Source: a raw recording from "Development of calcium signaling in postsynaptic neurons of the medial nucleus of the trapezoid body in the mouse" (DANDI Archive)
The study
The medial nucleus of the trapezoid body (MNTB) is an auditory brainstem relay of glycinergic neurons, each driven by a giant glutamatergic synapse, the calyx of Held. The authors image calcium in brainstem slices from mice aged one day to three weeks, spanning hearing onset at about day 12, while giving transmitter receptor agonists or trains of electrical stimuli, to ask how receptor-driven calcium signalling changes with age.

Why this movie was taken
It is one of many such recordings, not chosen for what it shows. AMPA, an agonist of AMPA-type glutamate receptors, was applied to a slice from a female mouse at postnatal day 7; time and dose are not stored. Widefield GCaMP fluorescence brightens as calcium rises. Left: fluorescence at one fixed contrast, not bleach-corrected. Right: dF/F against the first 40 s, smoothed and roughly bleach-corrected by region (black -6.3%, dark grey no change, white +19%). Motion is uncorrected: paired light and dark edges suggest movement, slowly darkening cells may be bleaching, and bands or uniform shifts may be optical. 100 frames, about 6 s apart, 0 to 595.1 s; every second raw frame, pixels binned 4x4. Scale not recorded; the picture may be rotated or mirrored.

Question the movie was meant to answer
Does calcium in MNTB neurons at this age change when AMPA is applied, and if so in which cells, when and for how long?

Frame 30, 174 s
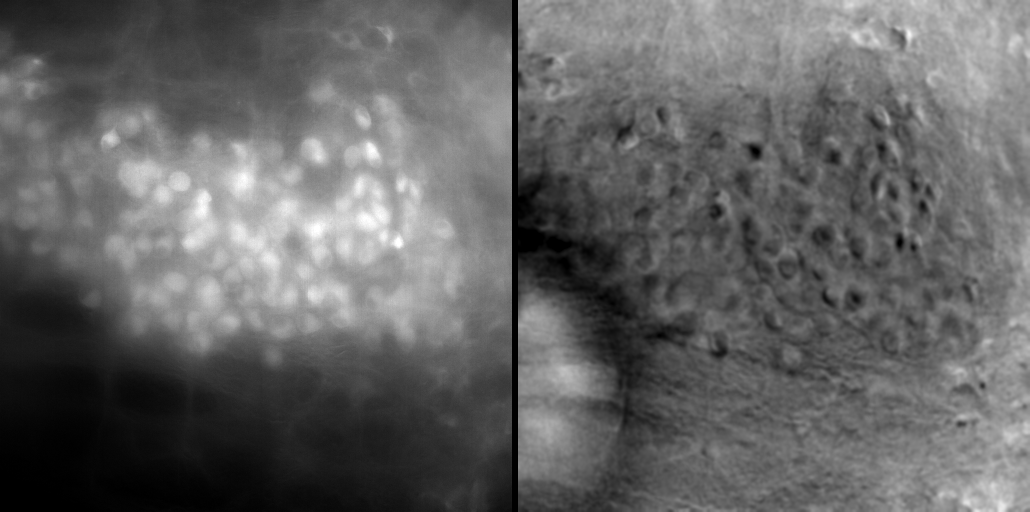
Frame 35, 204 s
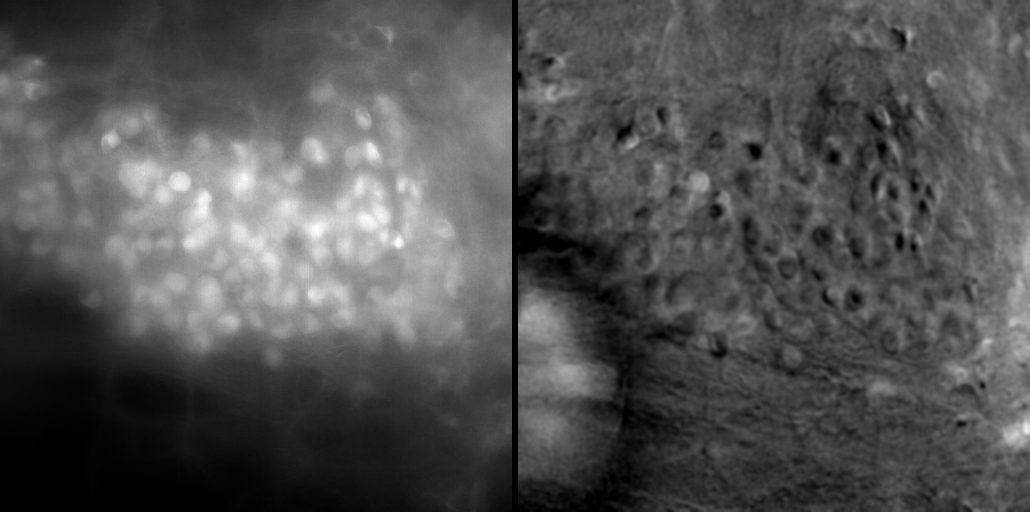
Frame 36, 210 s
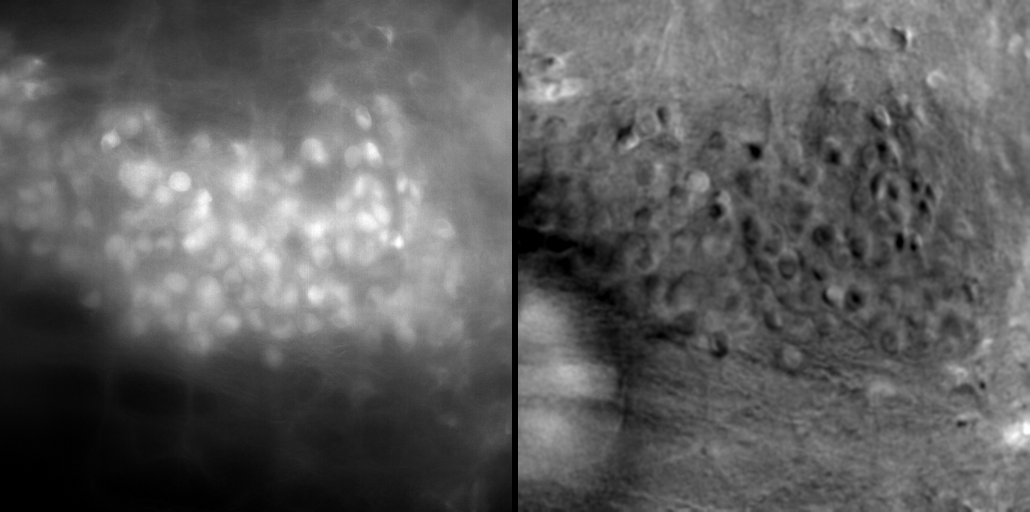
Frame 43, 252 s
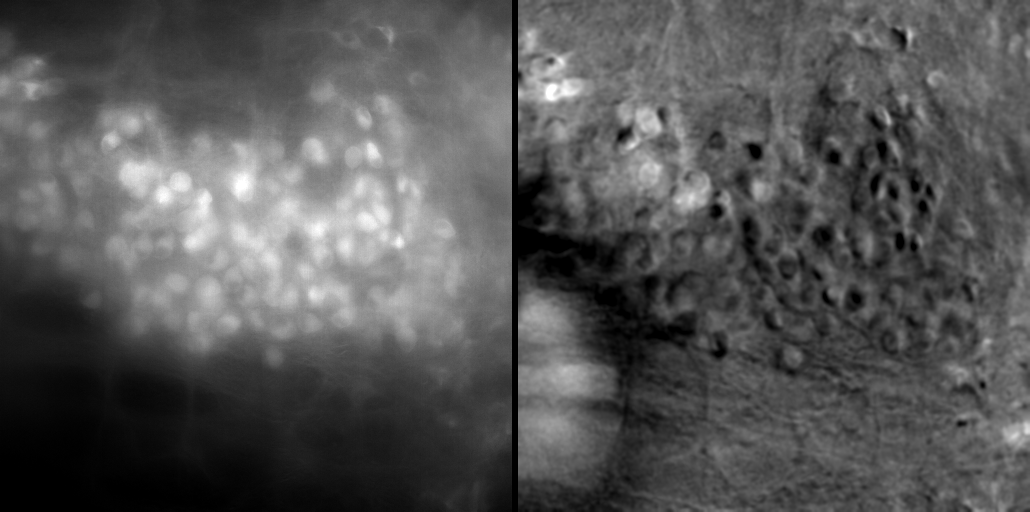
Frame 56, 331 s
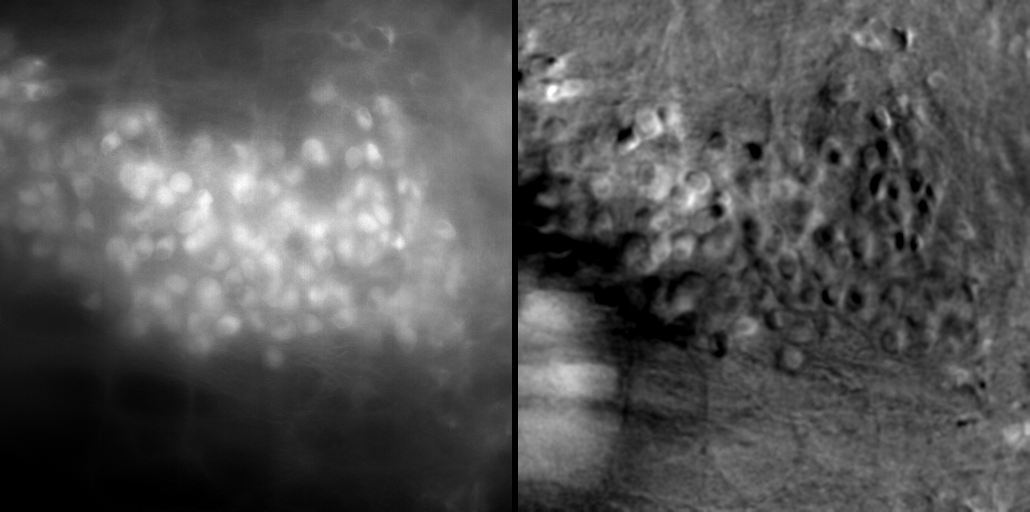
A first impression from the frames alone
The surround and the MNTB somata begin responding at opposite ends of the slice. Seen: the earliest and strongest surround rise is at and beyond the far end, including a cell cluster at the far margin, at about 162-192 s. Clear soma recruitment then starts at the opposite end (first soma about 186 s, cluster 222-252 s), reaches mid-nucleus by about 277 s, and reaches the far half mostly after 499 s. Inference: a single front of AMPA crossing the slice would be expected to recruit far-end somata first or together with the nearby surround. The opposed order makes drug access alone a weak explanation and points to a position-dependent property of the neurons, such as receptor number, excitability or maturity along the frequency map, or a different route of entry. The isolated early soma in the far half is an exception.

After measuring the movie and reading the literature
Surround brightens at once; MNTB cells follow patchily
In one newborn mouse brainstem slice given AMPA, tissue around the MNTB brightened almost at once along the top and far side, while a minority of the nucleus's own cells lit up one by one over the next minutes, the early ones mostly at one end (14 of 43 cells against 3 of 50), so the two did not start at opposite ends as first thought.

What cannot be tested comes first: no flow direction, dye, depth or medial-lateral orientation is recorded, so no cause can be separated here, and the pattern did not repeat in four measured movies.

In this P7 slice two populations react to AMPA on different clocks. Tissue outside the MNTB brightens at about 168-174 s. Of 93 somatic regions, 39 rise, from about 180 s to 560 s, with 2 mirror-image drops and no pre-drug events.

The claimed geometry is wrong for the surround. Its rise is larger on the far side, securely so in rows without flicker, but not earlier: half-rise is 167-171 s across the top from near to far end and down the far side. Row-banded flicker makes the near-end amplitude uncertain, 3-8%. In the reader's favour, discrete cells outside the nucleus step at 168-180 s near the far and upper margin and at about 204-216 s in a near-end cluster.

The somatic half is real as a bias. Before 300 s, 14 of 43 near-half regions rise against 3 of 50 far-half. It survives removal of overlapping regions (10/36 vs 3/44), use of raw soma signal (16/43 vs 3/50) and spatial blocking (29 blocks, rho -0.59), and is concentrated in the near-upper quadrant: 10/21 against 0/25 far-upper. Injected events show that the farthest quarter's silence is not poor sensitivity. But there is no significant order among responders before 390 s, three far-half cells respond by 277 s, and by the end the half-difference depends on threshold. The overall onset-position correlation (rho 0.42-0.51) reflects early near-end cells plus late, mainly mid-nucleus cells, not a demonstrated wave.

Could processing have made this? Widefield imaging mixes depths and scattered light, so neighbours are not independent; blocking addresses this only partly. Taking every second frame limits timing to 6 s, too coarse to exclude a fast surround front but far finer than the somatic delays. Display compression and binning do not explain round, step-like somatic events.

A slow lateral drug front is therefore unlikely, because of the surround's near-synchrony rather than an opposed order. A positional neuronal property is possible but unproven; local access in depth, cell health and the desensitization the authors discuss remain. The same mouse's NMDA movie gives rho -0.12 or, with a noisy detector, -0.28.

The paper averages 8-12 cells and gives no onset map. Non-simultaneous agonist recruitment is known in hippocampus and MNTB tonotopic conductance gradients are published. What is left is one slice's spatial bias.

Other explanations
(1) Position-dependent neuronal property along the frequency map: about 0.15. For: the bias in this slice; published MNTB tonotopic conductance gradients. Against: orientation unknown, no repeat in four movies, no order among early responders, early far-half cells. 
(2) Drug access as sole cause (depth, packing, near-upper entry): about 0.2. For: delays of minutes; the near-upper concentration could be a local entry route. Against: a lateral front is not seen in the surround and neighbouring somata differ by minutes. Needs reversed flow and inert dye; cannot be run. 
(3) Optical or motion artefact: about 0.05 for soma events; substantial for the size of the top and bottom surround bands. The lower-left dark/bright object may disturb near-lower cells. 
(4) Network recruitment: about 0.05, untested.

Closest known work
Nearest opened: PMC12839610 (opened, passages): hippocampal cultures and slices, neurons respond to agonists at different times, GABAergic cells leading, delays up to 80 s. Same: non-simultaneous recruitment by a bath agonist. Differs: tissue, cell types, no spatial gradient. What is left as new is a one-slice spatial bias of early responders in MNTB, cause unknown. 
PMC13679670 (opened, passages): same dataset; averaged AMPA responses and developmental decline; no spatial or onset analysis. 
PMC13314488 (opened, passages): P4-6 mouse MNTB; tonotopic pattern of sodium-current deficits in Scn2a+/- mice and cited K+ channel gradients; makes positional excitability plausible, no AMPA or calcium onsets. 
PMC8850952 and PMC5304411 (abstract openings only, not opened): MNTB structural gradients. Five searches found no report of opposed surround/soma onset.

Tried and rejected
Far-end-first surround: rejected on half-rise times. Pure flicker: rejected for flicker-free right-margin rows, partly true for top and bottom bands. Drift as source of soma events: rejected by registration, montage and mirror-drop control; sharpness falls slightly, most at the far end (2.71 to 2.32%), so some focus loss there is not excluded. Poor sensitivity in the farthest quarter: rejected by injection; a modest loss for 4% events remains at x 180-350. Duplicate ROIs and spatial clustering: bias survives. Baseline brightness: no difference. Travelling order among early responders: not found. Replication: none.

